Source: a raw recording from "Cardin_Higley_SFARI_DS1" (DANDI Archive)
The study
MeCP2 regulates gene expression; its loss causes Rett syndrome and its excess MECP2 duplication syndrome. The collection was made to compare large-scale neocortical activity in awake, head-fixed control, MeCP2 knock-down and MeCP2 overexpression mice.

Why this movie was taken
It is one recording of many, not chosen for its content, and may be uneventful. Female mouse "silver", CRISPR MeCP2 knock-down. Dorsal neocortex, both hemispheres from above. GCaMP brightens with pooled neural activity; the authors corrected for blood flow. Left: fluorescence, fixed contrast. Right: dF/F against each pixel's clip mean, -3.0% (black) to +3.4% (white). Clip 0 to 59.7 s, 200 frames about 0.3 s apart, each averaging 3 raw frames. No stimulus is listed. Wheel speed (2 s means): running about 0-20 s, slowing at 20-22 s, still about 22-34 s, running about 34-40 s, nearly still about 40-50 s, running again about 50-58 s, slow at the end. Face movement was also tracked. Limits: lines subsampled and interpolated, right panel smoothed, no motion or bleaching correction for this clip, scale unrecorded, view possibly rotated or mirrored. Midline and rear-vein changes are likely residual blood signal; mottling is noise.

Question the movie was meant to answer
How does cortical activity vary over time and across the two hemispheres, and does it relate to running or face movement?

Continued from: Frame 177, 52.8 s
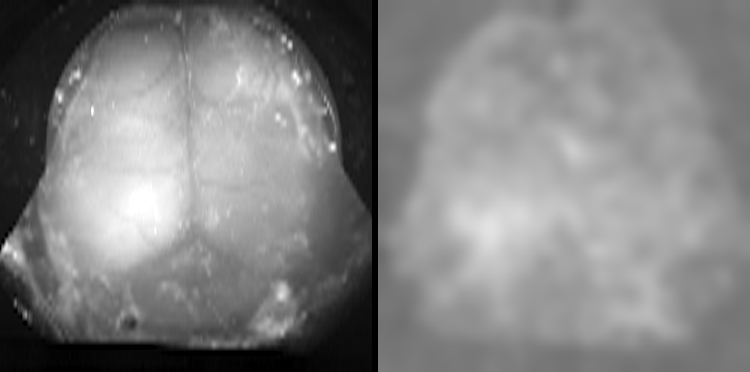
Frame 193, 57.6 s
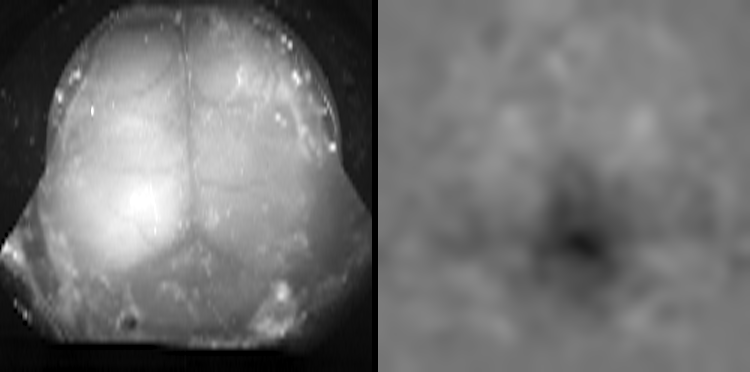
A fourth cortex-wide wave builds as the third run gathers speed, then decays to a smaller elevation while the mouse is still running. Posterior cortex, probably visual, rises first on both sides, more strongly in the more fluorescent hemisphere, and by 53.4 s it peaks there at about 3%, with posteromedial cortex at or near 3% and central cortex at 2-2.6% on both sides. Most of this remains as a shoulder near 2% to 54.6 s. The peak comes while the wheel averages 5 cm/s, before the 24 cm/s of the following two seconds, so shared arousal or thalamic drive at running onset could recruit both hemispheres, as around 35 s.

By 55.2 s posterior and posteromedial cortex of the more fluorescent hemisphere outlast central cortex; the posterior part fades to about 0.5% by 56.1 s. Central cortex holds at about 0.7-1.3% to 57.3 s and is still about 0.5% above its mean at 57.6 s as weak paired patches, with posterior cortex slightly low. Running again goes with a modest central elevation after a larger transient.

The rear veins swing from the top of the range at 54.3 s to well below their mean at 57.6 s, and tissue behind the cortex also brightens during the wave, so residual blood signal probably inflates its medial part.

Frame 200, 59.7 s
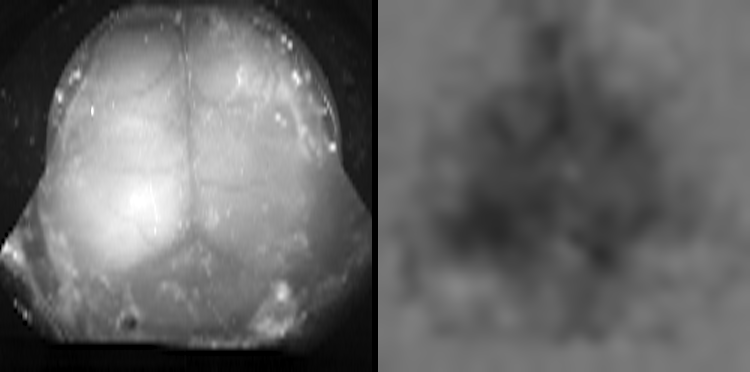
Both hemispheres lose activity together as the third run ends, the third time a broad decline has accompanied slowing. Central cortex is about 0.3% above its mean until 58.2 s, then falls over about 1.5 s to 1.3% below it on both sides by 59.7 s, while frontolateral cortex falls about half as much. Fading motor, sensory and arousal drive would let firing drop and calcium clear at this pace, and wheel speed and face movement both decline in these two seconds. The link with slowing is therefore more consistent, though similar drops also came during rest.

Posterior cortex of the more fluorescent hemisphere, probably visual, was already slightly low and ends lowest, at about 1.7% below its mean, against 1.1% opposite. Its swings are larger than its partner's throughout but closely parallel, so stronger, less diluted indicator signal may exaggerate its apparent independence.

The rear veins brighten briefly by 58.2 s with little cortical change, but then fall by nearly 3% together with cortex. Tissue behind the cortex also drops, by about 1.2%, and the anterior midline by 1%. Residual blood signal therefore probably contributes to this decline as it may to the earlier ones.

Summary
Cortical neurons take up calcium as they fire, and GCaMP pools this across each patch of cortex. Shared thalamic and neuromodulatory input, aligned by callosal axons, probably makes the hemispheres rise and fall together here. During the first run, a wave peaked on both sides at 1.2 s and decayed to a small central elevation (about 0.6%) that lasted until slowing. Central, probably somatomotor, cortex then fell to about 2% below its mean at 22.5 s and dipped repeatedly at rest (24.3, 25.8, 27.0-28.5 and 31.2 s). A brief wave at 33.3 s preceded the second run, and a larger one at 35.1-35.7 s came near its start. The deepest deficit (about -2.7%) came at 43.8-46.2 s, when the mouse was still and its face quiet. Another wave peaked at 53.4 s as the third run gathered speed; activity fell again by 59.7 s. Posterior, probably visual, cortex of the more fluorescent hemisphere often swung more than its partner. Residual blood signal probably inflated many changes, especially near the veins; sideways tissue movement was too small to explain them.

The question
Largely answered for this clip, with one caveat. Activity varied as waves and dips shared by both hemispheres (central areas r = 0.98, posterior 0.96), with smaller swings in the dimmer hemisphere. In two-second averages central cortex was about 0.9% above its mean while running and 1.1% below when still or nearly still, and followed wheel speed (r about 0.75) and face movement (r about 0.8). The two behaviours rise together (r = 0.69), so their effects cannot be separated cleanly; in still or nearly still periods central cortex still tended to follow face movement (r about 0.6, only 14 averages). The relation is with state more than speed: faster running did not mean more activity, and the largest waves (1.2, 35.1-35.7, 53.4 s) came in or next to periods when wheel speed was rising, then decayed while running continued. The caveat is blood. The anterior midline follows the wheel even more closely (r = 0.89), so part of the relation may be vascular. A second recording of this mouse showed the same cortical pattern; in one control mouse's clip the veins followed the wheel but central cortex did so only weakly. These few clips say nothing about MeCP2's effect.

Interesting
1. Posterior cortex of the more fluorescent hemisphere exceeded its partner most at 41.1-41.4 s, rising twice as far. Local recurrent firing or unequal input could explain this, but the partner rose too, and other posterior rises were parallel on both sides, so unequal expression may explain much of it. Confidence in true independence is low. Matching expression across hemispheres, mapping visual areas and recording spikes on both sides would test it.

2. Central cortex dipped irregularly at rest, about 1.5-3 s apart, with abrupt rebounds such as the 0.3 s jump at 24.6 s. These may be brief arousal events: whisker twitches in still mice activate cholinergic and noradrenergic axons (PMC10238096). The dips are clear, their cause is not, because the veins changed with them. Frame-rate pupil and face tracking and a calcium-independent fluorophore would help.

3. Central cortex rebounded at 33.0 s, before the wheel moved, and the waves near run starts faded to a plateau. Cortex may respond most to the change into an active state. However, large draining veins lose haemoglobin early in locomotion (PMC11931294), and even calcium-insensitive GFP brightens by about 1% at locomotion onset under two-photon imaging (PMC12119086), so confidence is low to moderate. Aligning many run onsets to full-rate wheel data, across genotypes and with GFP controls, would test it.

